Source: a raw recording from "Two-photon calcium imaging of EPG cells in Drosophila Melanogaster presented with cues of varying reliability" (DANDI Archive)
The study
The authors image EPG neurons, the head-direction (compass) cells of the Drosophila central complex, in head-fixed flies walking on an air-supported ball with visual and/or wind cues. They ask how cue reliability shapes the head-direction signal and how cues are combined and learned.

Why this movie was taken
It is one of many recordings, not chosen for what it shows. An adult female (fly 68, 60D05/GCaMP7f) sees a bright stripe rotating in open loop, independent of her turns; its speed, direction and position are not given. GCaMP7f brightens with calcium. The protocerebral bridge runs across the frame; each half maps the full circle of directions. Top: fluorescence, mean of 12 planes. Bottom: rise above each pixel's 20th percentile, where leftover brain movement also shows. 138 frames, 0 to 29.88 s, two volumes averaged per frame; rotated, perhaps mirrored, motion-corrected, smoothed, fixed contrast; no scale. Depth is lost in averaging. Heading on the ball (recorded 0 to 27 s): net turn to about -124 degrees by 10 s, almost no turning until about 18 s, small turns to about 22 s, then to -234 degrees at 27 s.

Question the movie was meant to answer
How is EPG activity distributed along the bridge over time while the stripe rotates, and how does it relate to the fly's own turning?

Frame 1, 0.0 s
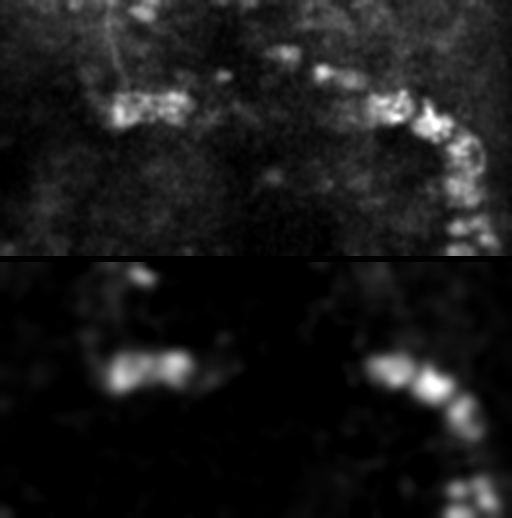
EPG neurons are the fly's compass cells. From other work, each has dendrites in one wedge of the ring-shaped ellipsoid body and sends an axon to a glomerulus in one half of the protocerebral bridge. Recurrent excitation and broad inhibition normally sustain a single activity bump on the ring, which appears in the bridge as two bumps, one per half [PMC9477501]. PEN neurons push the bump when the fly turns, while visual ring neurons tether it to landmarks through plastic inhibitory synapses. Here the stripe rotates regardless of her turns, so vision and self-motion can disagree, and bump movement may show which the compass follows.

At the start the network already holds a localized heading estimate. GCaMP7f reports raised calcium in two adjoining glomeruli in one half, and in a run of about three in the other, strongest in the middle one. Glomeruli between these groups, toward the midline, show almost no rise, consistent with inhibition confining the activity. The next glomerulus out from the longer run is visible in raw fluorescence but scarcely above its own baseline. Small spots beyond it, and one near a thin neurite above the opposite half, cannot be read as activity, because brain movement may have brought other structures into view. One frame cannot reveal which cue set this position.

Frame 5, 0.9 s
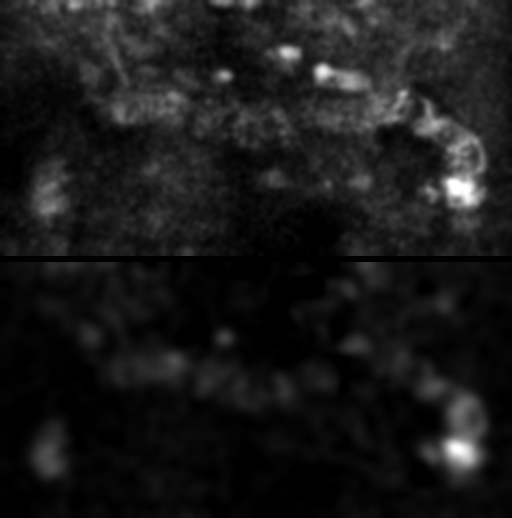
The compass bump is rotating: in the half with the longer run, GCaMP7f signal falls from the inner glomeruli outward while the outermost one switches on by 0.2 s and is the peak by 0.4 s, although brain movement at the very start may exaggerate that first step. In the other half, the original pair fades, weak signal spreads toward the midline, and an outer-end glomerulus lights up by 0.9 s. Both bumps therefore travel the same way along the bridge, one outward and one inward, with the latter wrapping to its outer end as expected when each half maps a full circle.

The peak moves about two glomeruli, roughly 100 degrees, in under a second. Fading calcium probably leaves a trailing tail, so broad inhibition may silence those cells sooner than GCaMP shows. The fly turns about 41 degrees in this first second, so PEN drive from her turn could contribute, but the bump travels more than twice as far. The stripe may supply the rest.

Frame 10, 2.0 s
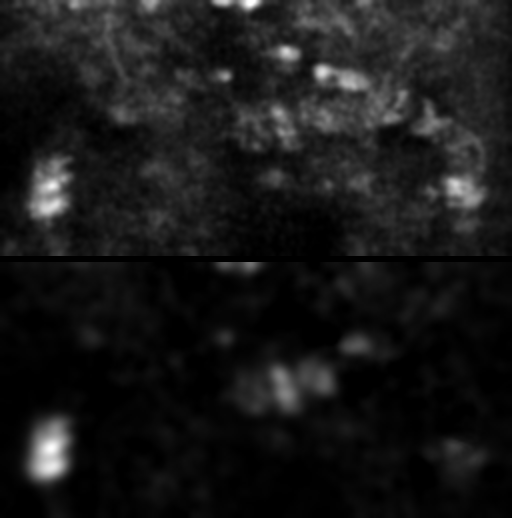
The compass bump completes its rotation across the seam in the bridge's map, then pauses. In the half where the outermost glomerulus led, GCaMP7f signal there falls from 1.1 s and is nearly gone by 2.0 s, while two glomeruli beside the midline rise together, clearly by 1.5 s. The opposite half loses its weak inner signal, and its outermost glomerulus becomes the strongest on the bridge. From other anatomical work, wedges of the ring project alternately to the two halves, offsetting their maps by 22.5 degrees [PMC9477501], so the outer glomerulus of one half maps between the two innermost of the other. This three-glomerulus pattern is thus a single position on the ring, not two competing bumps.

Fading and rising signals overlap around 1.3 s, as expected if neighbouring EPGs recruit each other and broad inhibition suppresses those left behind. The pattern then holds from 1.5 to 2.0 s. The bump advances a further 80 degrees or so while the fly's recorded heading changes by only about 2 degrees between 1 and 2 s, so her turning explains this leg poorly. Visual drive from the stripe is likelier, but without the stripe's position it cannot be credited outright.

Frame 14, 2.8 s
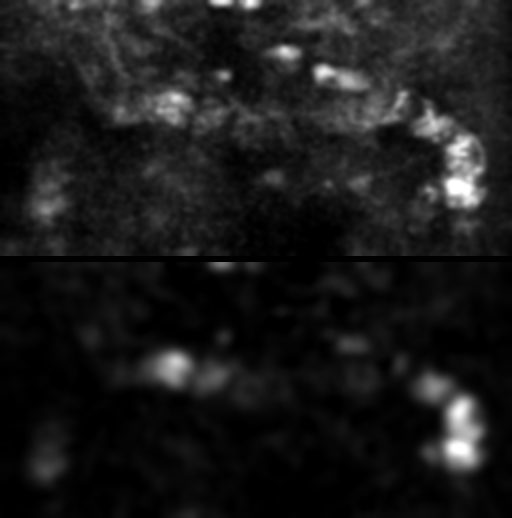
The compass bump reverses and heads back toward its starting position. In the half where the outermost glomerulus went dark earlier, EPG calcium returns there by 2.2 s, then in the next glomerulus inward by 2.6 s and a third by 2.8 s. In the opposite half, the outermost glomerulus fades while the peak passes the midline and settles a few glomeruli outward. Both bumps retrace the earlier route, again crossing the map's seam, so the halves still report one heading.

The outermost glomerulus stays bright as its inner neighbours ignite, so the bump widens. This probably combines new recruitment with slow calcium clearance, and stronger drive may explain the higher peaks.

The earlier pause was thus a turning point. The fly did not visibly turn back: her recorded heading moves about 11 degrees further in its first direction between 2 and 3 s, so PEN drive from a reversed turn is unlikely. A stripe rotating steadily in one direction, tracked one-to-one, cannot explain both movements either. A change in the stripe's direction, or a compass pushed one way by her turns and pulled the other by the visual cue, remain possible.

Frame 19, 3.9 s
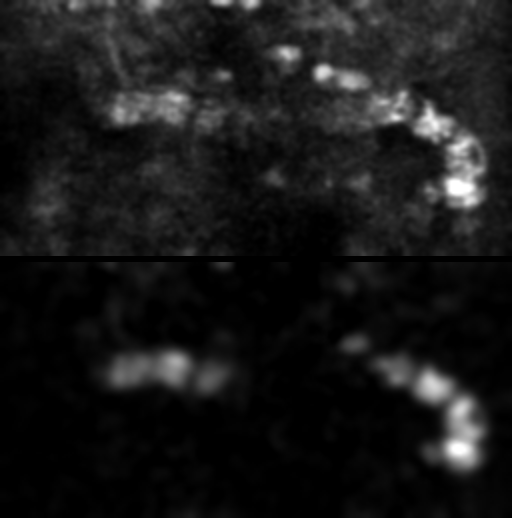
The compass bump finishes its return, overshoots slightly relative to where it ends, then edges back. In the half with the outermost glomerulus lit, EPG calcium falls there from 3.1 to 3.5 s while the third glomerulus inward becomes the peak and the fourth switches on. In the opposite half, the last outer-end signal disappears by 3.3 s and a glomerulus ignites just outward of the former peak. This is close to the starting position, but broader.

From 3.7 s the outermost glomerulus rebrightens as the third and fourth dim, and across the midline the innermost active glomerulus strengthens as the outer one weakens. This matched shift, probably less than one glomerulus, suggests the ring is moving one heading estimate rather than the halves fluctuating separately.

Slow calcium clearance cannot explain the rebrightening, so those cells are probably being driven again. A small turn by the fly, or competing visual and self-motion inputs, could cause both the rebound and the wide bump.

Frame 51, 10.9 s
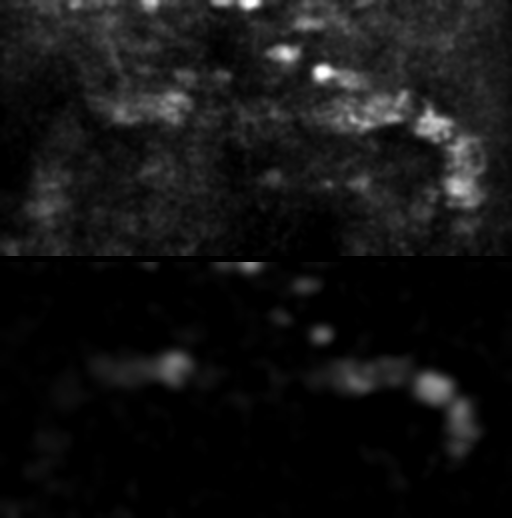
The compass bump makes a second swing, then starts to travel by another route. From 4.1 to 5.2 s EPG calcium again runs outward and across the map's seam, overshooting one glomerulus beyond the earlier pause, while the fly turns about 36 degrees between 4 and 5 s. It retreats, and by 6.1 s the first half's outermost glomerulus is bright again. Around 7.0 to 7.4 s that glomerulus fades while a separate group ignites partway along each half, with little activity at the seam between them, so the bump probably jumps rather than slides. It then moves back toward the seam, inward in one half and outward in the other, and from about 8.7 to 10.0 s rests there, narrow, in two glomeruli beside the midline and the opposite outermost one.

The bump dims until 10.5 s and, by 10.9 s, reappears several glomeruli away in both halves, near its starting position but weaker and broader than at 3.9 s. The fly has nearly stopped turning by about 8 to 10 s, so self-motion explains this move poorly. Visual input from the stripe probably pulls it, although spontaneous slippage is possible. Activity kindles on both sides of the new position at 10.7 s, so competing drives may have weakened the old bump before a new one won.

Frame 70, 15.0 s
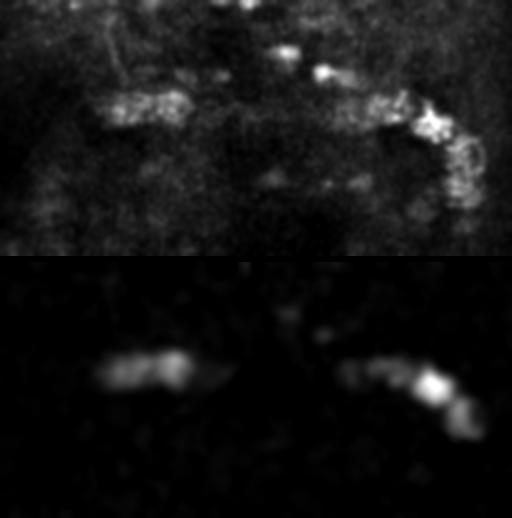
The compass sweeps around the ring while the fly barely turns, so the stripe or the network itself, rather than PEN drive from turning, is probably moving it. At 11.6 s the EPG bump is still broad and near its starting position. In one half calcium then passes inward through adjoining glomeruli, while the other half nearly empties at 12.2 s and then lights up toward its outer end. By 13.1 s the bump is compact at the familiar pause heading, two glomeruli beside the midline plus the opposite outermost one. This leg covers about 150 degrees in 1.8 s, near 85 degrees per second, through the inner glomeruli, the opposite side of the ring from the first swings. The bump holds to 13.7 s, then changes abruptly: by 14.2 s outer glomeruli ignite in one half while an inner group lingers, and by 14.6 to 15.0 s activity settles near the start, with a stronger peak than at 11.6 s.

The first leg is one bump sliding. The return looks like one group dying while another grows, so a reset to the old heading and a rapid completion of the circle both remain possible. Either way, the return happens without a turn back by the fly.

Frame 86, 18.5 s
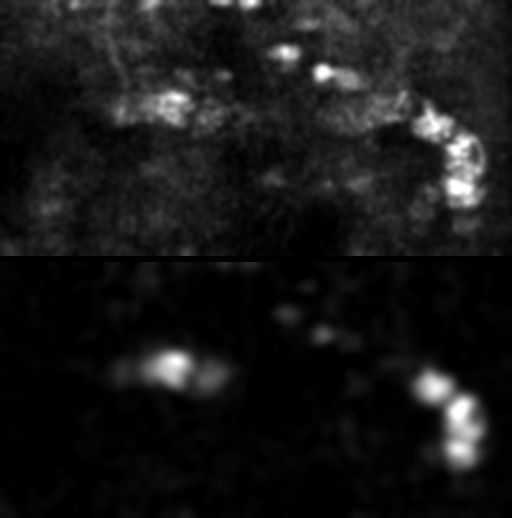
The compass bump makes an almost full circuit of the ring instead of swinging back, while the fly barely turns. EPG calcium spreads and weakens by 15.7 s. In the half with the stronger peak it then shifts to the inner glomeruli by 16.1 s and to the midline by 17.4 s, while the other half shifts outward to its outermost glomerulus. At 17.9 s the first half's outer end ignites alongside lingering inner signal. By 18.5 s its three outer glomeruli and a few inner glomeruli opposite are bright, with the rest nearly silent, as expected when inhibition restores a single bump.

The circuit averages about 90 degrees per second but is uneven: a smooth sweep near 85 degrees per second, a slower stretch at the seam, then a leap of about three glomeruli within a second. One-way movement without matching turns suggests the rotating stripe is pulling the bump through visual ring neurons, though spontaneous drift remains possible. Passing both familiar headings in a single circuit weakens the case for two favoured positions. Strength varies with heading, perhaps from uneven visual inhibition. The final peak is the brightest for several seconds although the recorded heading changes by only a degree or two, so forward walking or arousal, which are not recorded, may have raised the gain.

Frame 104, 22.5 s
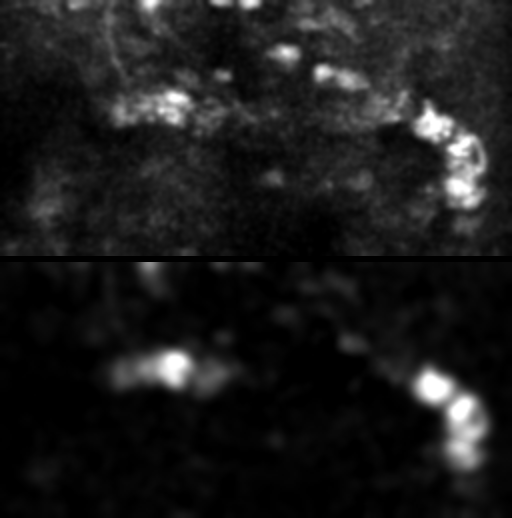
The compass bump swings out and back instead of completing another circuit. By 19.2 s EPG calcium still edges the way it was going, recruiting a fourth glomerulus inward in one half as the other half's activity spreads outward. It then reverses: by 19.8 s the first half's outermost glomerulus leads, and by 21.2 s the bump is across the map's seam, in the opposite outermost glomerulus with weaker midline activity. It retraces this path, and by 22.5 s is nearly where it was at 18.5 s. Calcium passes through adjoining glomeruli both ways, so one bump probably slid rather than being replaced.

The swing spans roughly three glomeruli, or 135 degrees, while the fly makes only small turns. A stripe turning steadily one way would not drive both legs, so PEN drive from those turns, a change in stripe direction, or slippage toward a favoured heading are all possible. This return to both headings partly revives the favoured-position idea. Calcium is again weakest in most glomeruli near the seam, consistent with uneven visual inhibition.

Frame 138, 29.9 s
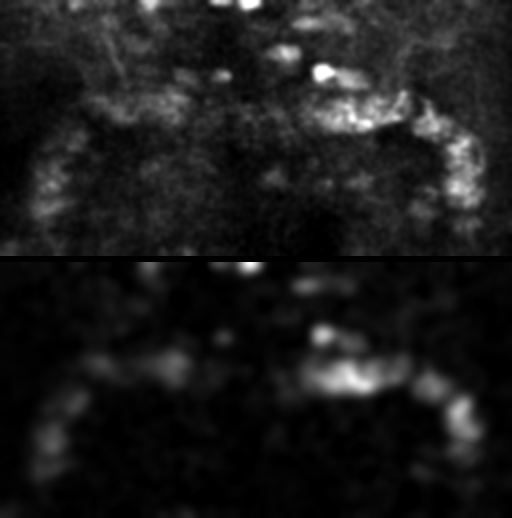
The compass makes one more full swing, then ends the movie with a divided heading signal. The EPG bump is strong near its usual start at 22.9 s, runs outward and across the map's seam, and from 24.6 to 25.3 s sits in the opposite outermost glomerulus and the pair beside the midline. It returns by 26.0 s, and by 27.5 s slides inward from the outer glomeruli in one half and outward in the other. The fly turns the same way during both legs, roughly 45 degrees while the bump goes out and 35 while it comes back, so the compass does not simply integrate her turns.

At 27.9 s calcium drops in both halves and the outermost glomerulus briefly leads again. Activity is broad and weak at 28.4 s, then gathers at the seam by 28.8 s. By 29.9 s one half has a strong inner and a weaker outer peak, and the other has weak activity along much of its length. Competing inputs are probably sustaining two headings before inhibition selects one, and slow calcium clearance may prolong the overlap.

The bump at 27.9 s is dimmer and broader than at nearly the same heading at 26.0 s, so uneven visual inhibition alone cannot explain its strength. A transition between headings or reduced walking drive is possible, but heading is unrecorded after 27 s.

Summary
The EPG network usually holds one heading estimate as a calcium bump on the ellipsoid body ring, read out as paired bumps in the bridge. From other work, ring neurons tether it to visual cues and PEN neurons shift it when the fly turns. Here the bump rarely rests. It leaves its starting heading within the first second, crosses the seam in the bridge's map by 1.5 to 2.0 s, and returns by about 3.6 s.

The same cycle continues throughout. The bump is at or close to the start heading at about 3.5, 11.3, 15.1, 19.0, 22.9 and 26.8 s, with a pulse displaced one or two glomeruli inward at 7.4 s. It is at the seam at about 1.7, 5.5, 9.4, 13.5, 17.5, 21.2, 24.9 and 29.0 s. These headings are three to four glomeruli apart, almost opposite on the ring, and the period is about 3.9 s. The apparent favoured positions are therefore probably two phases of one rhythm. The route changes: swings out and back across the bridge's outer end early (0 to 6 s) and late (19 to 27 s), but one-way sweeps through the inner glomeruli between 7.4 and 17.4 s, separated by abrupt transitions or a completed circuit.

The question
Partly answered. EPG activity usually forms one compact group per half, moving in register and wrapping at the bridge ends, with weak, spread transitions (about 7, 10.7, 14.2, 28.4 and 29.9 s). It does not simply follow the fly's turning: the bump kept cycling from 10 to 18 s while she hardly turned, and from 23 to 27 s it swung roughly 180 degrees each way while she turned steadily in one direction. The stripe is the best candidate driver. In another open-loop recording from this fly the bump cycles every 1.9 s, and in one from a different fly every 5.9 s, as expected if stripe speed differed between recordings; a closed-loop wind recording shows no such fast, regular rhythm. Stripe position and speed are missing, though, two recordings from a third fly show no clear rhythm, and the swings show that the bump did not track a steadily rotating stripe one-to-one throughout.

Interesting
1. The rhythm near 3.9 s persists whether the bump swings or circles, equivalent to about 93 degrees per second if each cycle is one stripe rotation. The rhythm is certain and a visual cause likely. Changing stripe speed, or darkness, should change or abolish it.

2. The route around the ring differs between behavioural states. One-way sweeps mostly fall in the period with little turning, and swings mostly while the fly turns. Her turning may push the bump one way while the stripe pulls it the other, or the map may be poorly anchored when the stripe is behind her. Confidence is low, with few cycles. Aligning bump, stripe and ball velocity, and silencing PEN neurons, would test this.

3. Bump strength falls and recovers with behaviour. At the seam the peak signal drops about 40 percent from 5.5 to 13.5 to 17.5 s, then recovers by 21 to 25 s; at the start heading it is also lowest during stillness, apart from the displaced 7.4 s pulse. The recovery argues against bleaching. Another recording from this fly likewise dims while she is still and brightens about when turning resumes, and other work finds stronger EPG bumps at higher rotational speed [PMC9729112, PMC5440168]. Here brightening at 18 s precedes any large recorded turn, so forward walking or arousal may matter. Regressing amplitude on both walking speeds would help.

4. At 29.9 s one half has inner and outer peaks while the other is weakly active along its length, much as in the transition at 14.2 s. Competing inputs may briefly hold two headings, although a fast jump blurred by slow calcium clearance could look similar. Confidence is low. Faster imaging of the ellipsoid body during abrupt cue jumps could separate these.

